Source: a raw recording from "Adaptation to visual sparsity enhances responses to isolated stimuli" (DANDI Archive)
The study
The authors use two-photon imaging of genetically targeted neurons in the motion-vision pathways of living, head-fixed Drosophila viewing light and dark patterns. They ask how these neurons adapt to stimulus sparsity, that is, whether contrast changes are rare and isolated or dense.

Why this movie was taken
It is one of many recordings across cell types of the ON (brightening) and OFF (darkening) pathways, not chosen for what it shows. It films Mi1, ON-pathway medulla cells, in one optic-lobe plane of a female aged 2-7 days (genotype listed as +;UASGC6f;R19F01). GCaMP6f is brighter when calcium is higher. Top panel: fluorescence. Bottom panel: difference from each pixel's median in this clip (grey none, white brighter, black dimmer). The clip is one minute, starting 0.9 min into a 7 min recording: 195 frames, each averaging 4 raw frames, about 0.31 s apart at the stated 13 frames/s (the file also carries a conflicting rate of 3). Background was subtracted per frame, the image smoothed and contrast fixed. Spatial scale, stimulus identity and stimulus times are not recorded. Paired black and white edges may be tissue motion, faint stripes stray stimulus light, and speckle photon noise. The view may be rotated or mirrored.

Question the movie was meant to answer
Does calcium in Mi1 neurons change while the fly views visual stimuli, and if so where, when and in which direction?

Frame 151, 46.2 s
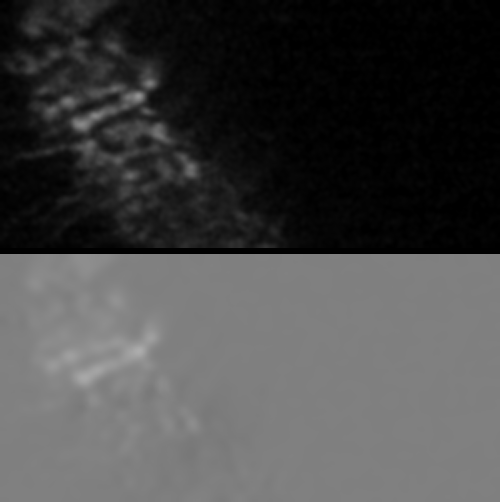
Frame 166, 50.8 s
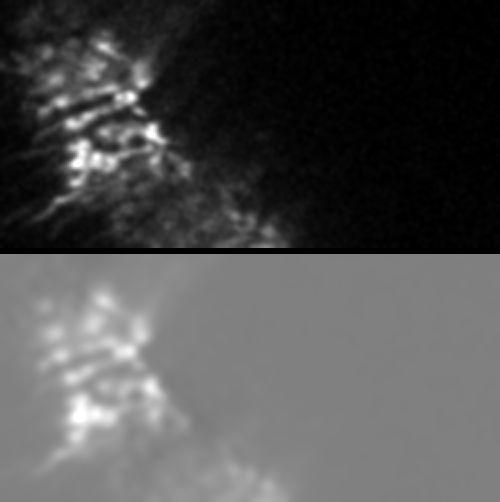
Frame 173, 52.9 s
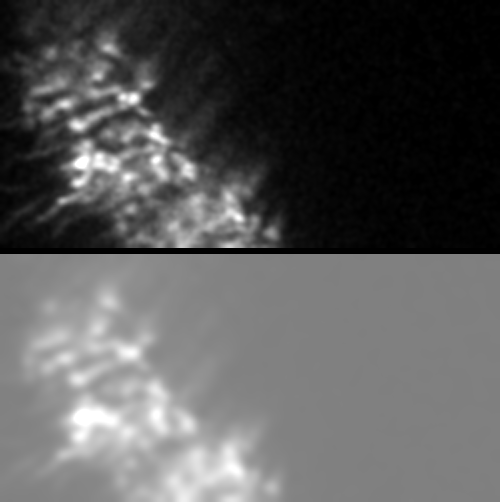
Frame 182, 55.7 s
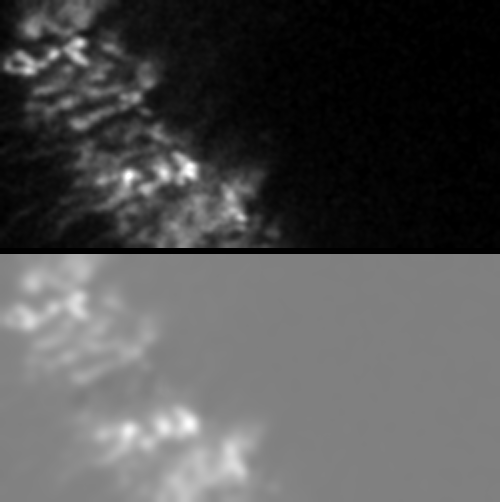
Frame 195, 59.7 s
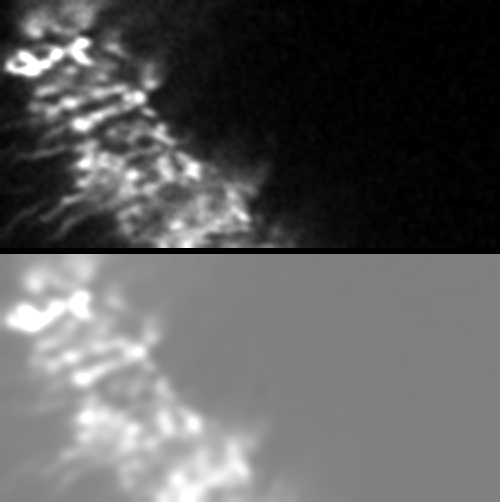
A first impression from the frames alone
Mi1 response peaks do not decline over nine seconds of dense activity, and some of the largest come last. From 50.5 s most columns stay above median and are driven repeatedly. The largest lower-end response among the frames shown comes at 57.8 s, and the uppermost chain is brightest at 59.7 s, well above its 26.8 s and 54.5 s levels. If the input is roughly constant, rapid downward adaptation should shrink successive peaks. Mi1 may therefore adapt little over this time, add successive responses on an uncleared baseline, or gain excitability. The stimulus is unknown, so later peaks may simply reflect stronger or better-placed brightening. The clip also ends during the rise, so any later decline is missed.

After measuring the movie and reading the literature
Fly neurons stay active through nine busy seconds
When the picture shown to the fly apparently became busy, a class of brightness-sensing neurons stayed active for the remaining nine seconds, with the late peaks largest only at the two ends of the imaged band, and the unknown stimulus may explain this better than any change in the cells.

What could not be tested comes first. The stimulus file, identical early and late flashes, and the rest of the recording are unavailable, so this clip cannot measure adaptation or excitability. It shows one dense block in one fly.

Mi1 cells carry brightening signals through the medulla. For 50 s the band shows eight brief waves about 6 s apart. At frame 165 it switches to sustained, patchy activity until the clip ends. In 119 of 150 local regions the block maximum exceeds every earlier sweep. That change is large and real.

That the largest responses come last is true only in places. With equal windows and without the final frame, later maxima are larger in 11 of 11 regions at the top and 51 of 67 at the lower end, but in 5 of 23 upper and 3 of 49 middle regions. Overall that is 70 of 150, within the range from shifting the same frames (20-133), and the regions amount to about five independent units. The parallel fibres peak before the block. The final frame alone supplies 24 maxima.

After the first 2 s, no band-wide trend is detected (p=0.54 and 0.35). The test finds an imposed 6% per second but not 3%, so modest adaptation could be missed. Rises above the preceding trough go from about 2.5 times baseline to 1.3, then 1.8, which leans against growing excitability, although registered local range recovers. Signal after isolated sweeps falls to 0.14 of peak or less within 0.92 s, so residual calcium should not accumulate.

Could processing produce it? Averaging four raw frames blurs brief peaks and could change single-frame rankings, but not a sustained switch. The clip's end truncates the block in mid-rise, which inflates 'largest last'. The clip median is set by the quiet period, so the lower panel exaggerates the block; measurements used the upper panel. Fixed contrast clips a few pixels, and removing them changes little. Sideways drift does not create the pattern; focus change is untested.

Elsewhere, sustained blocks in Mi1 785 and Tm1 920 are near-flat. Mi1 747 and Mi1 880 change sign or size with the window.

The best inference is retinotopic following of an unknown denser stimulus. The nearest opened paper, PMC10522332, says fly contrast adaptation is faster than 1-2 s, so a plateau over nine seconds neither contradicts adaptation nor shows its absence. 'Already known' means expected from that, not that this trace was found in print; the source paper was read only as an abstract.

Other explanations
1. Slow downward adaptation hidden by stronger or better-placed stimulation, about 10%. For: median increments are lower in frames 179-194 than in 169-178. Against: they partly recover, and registered range returns to its early value. A decline up to about 3%/s would be missed.
2. True gain in excitability, including arousal, about 5%. For: 62 of 78 top and lower-end ROIs are larger late. Against: 8 of 72 in the rest, and increments do not grow. No behaviour recorded.
3. Summation on uncleared calcium or sensor signal, about 5%. Against: after isolated sweeps the band mean falls to at most 0.14 of peak by 0.92 s, too fast to build over nine seconds. For: minima rise, which closer events also explain.
4. Focus or tissue movement, about 5%. Registration keeps the pattern; correlation with the quiet reference is lower in the block (0.72-0.91) than in most sweeps (0.83-0.93), as patchy activity would give, but a focus change is not excluded.

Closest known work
Nearest opened: PMC10522332, a behavioural study of fly turning whose Discussion says fly visual gain adapts to contrast, faster than 1-2 s, citing Drews 2020 and Matulis 2020. Same: implies adaptation is settled within nine seconds, so a plateau is expected. Differs: no comparable Mi1 imaging in the passages read. Left as new: only the uneven late growth at the top and lower end in this one block, which unknown local stimulation may explain.
PMC7003801 (Matulis et al. 2020, temporal contrast adaptation in direction-selective circuits): tried, not in the open collection, title only; probably the most direct comparison.
PMC11450186 (opened): rapid luminance gain control in transmedullary neurons; luminance, not sparsity, and no Mi1 result in the passages read.
PMC13211874 (opened): C2 silencing delays and increases the gain of Mi1 responses; same cell, circuit manipulation, not a time course.
PMC2628724 and PMC2628722 (not opened; abstracts): photoreceptor and LMC adaptation over seconds can enhance responses; voltage, different cells.

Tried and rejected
Band-wide upward trend after recruitment: not detected by two nulls; power is limited to about 6%/s. The trend from frame 166 (p=0.0005) is the 2 s recruitment ramp plus the last frame. Late-over-early count across the band: 70 of 150, within the shifted-frame range 20-133. Steadily shrinking increments: later medians lower but not monotonic, not matched by registered range. Slow accumulation: fast decay after sweeps. Bleaching: wrong direction. Repeated frames: none. Saturation: thirds similar without saturated pixels. Lateral motion: measured with a positive control; the first phase-correlation estimate was discarded as biased by moving activity. Middle-band fall as an adaptation signal: not significant by bin.

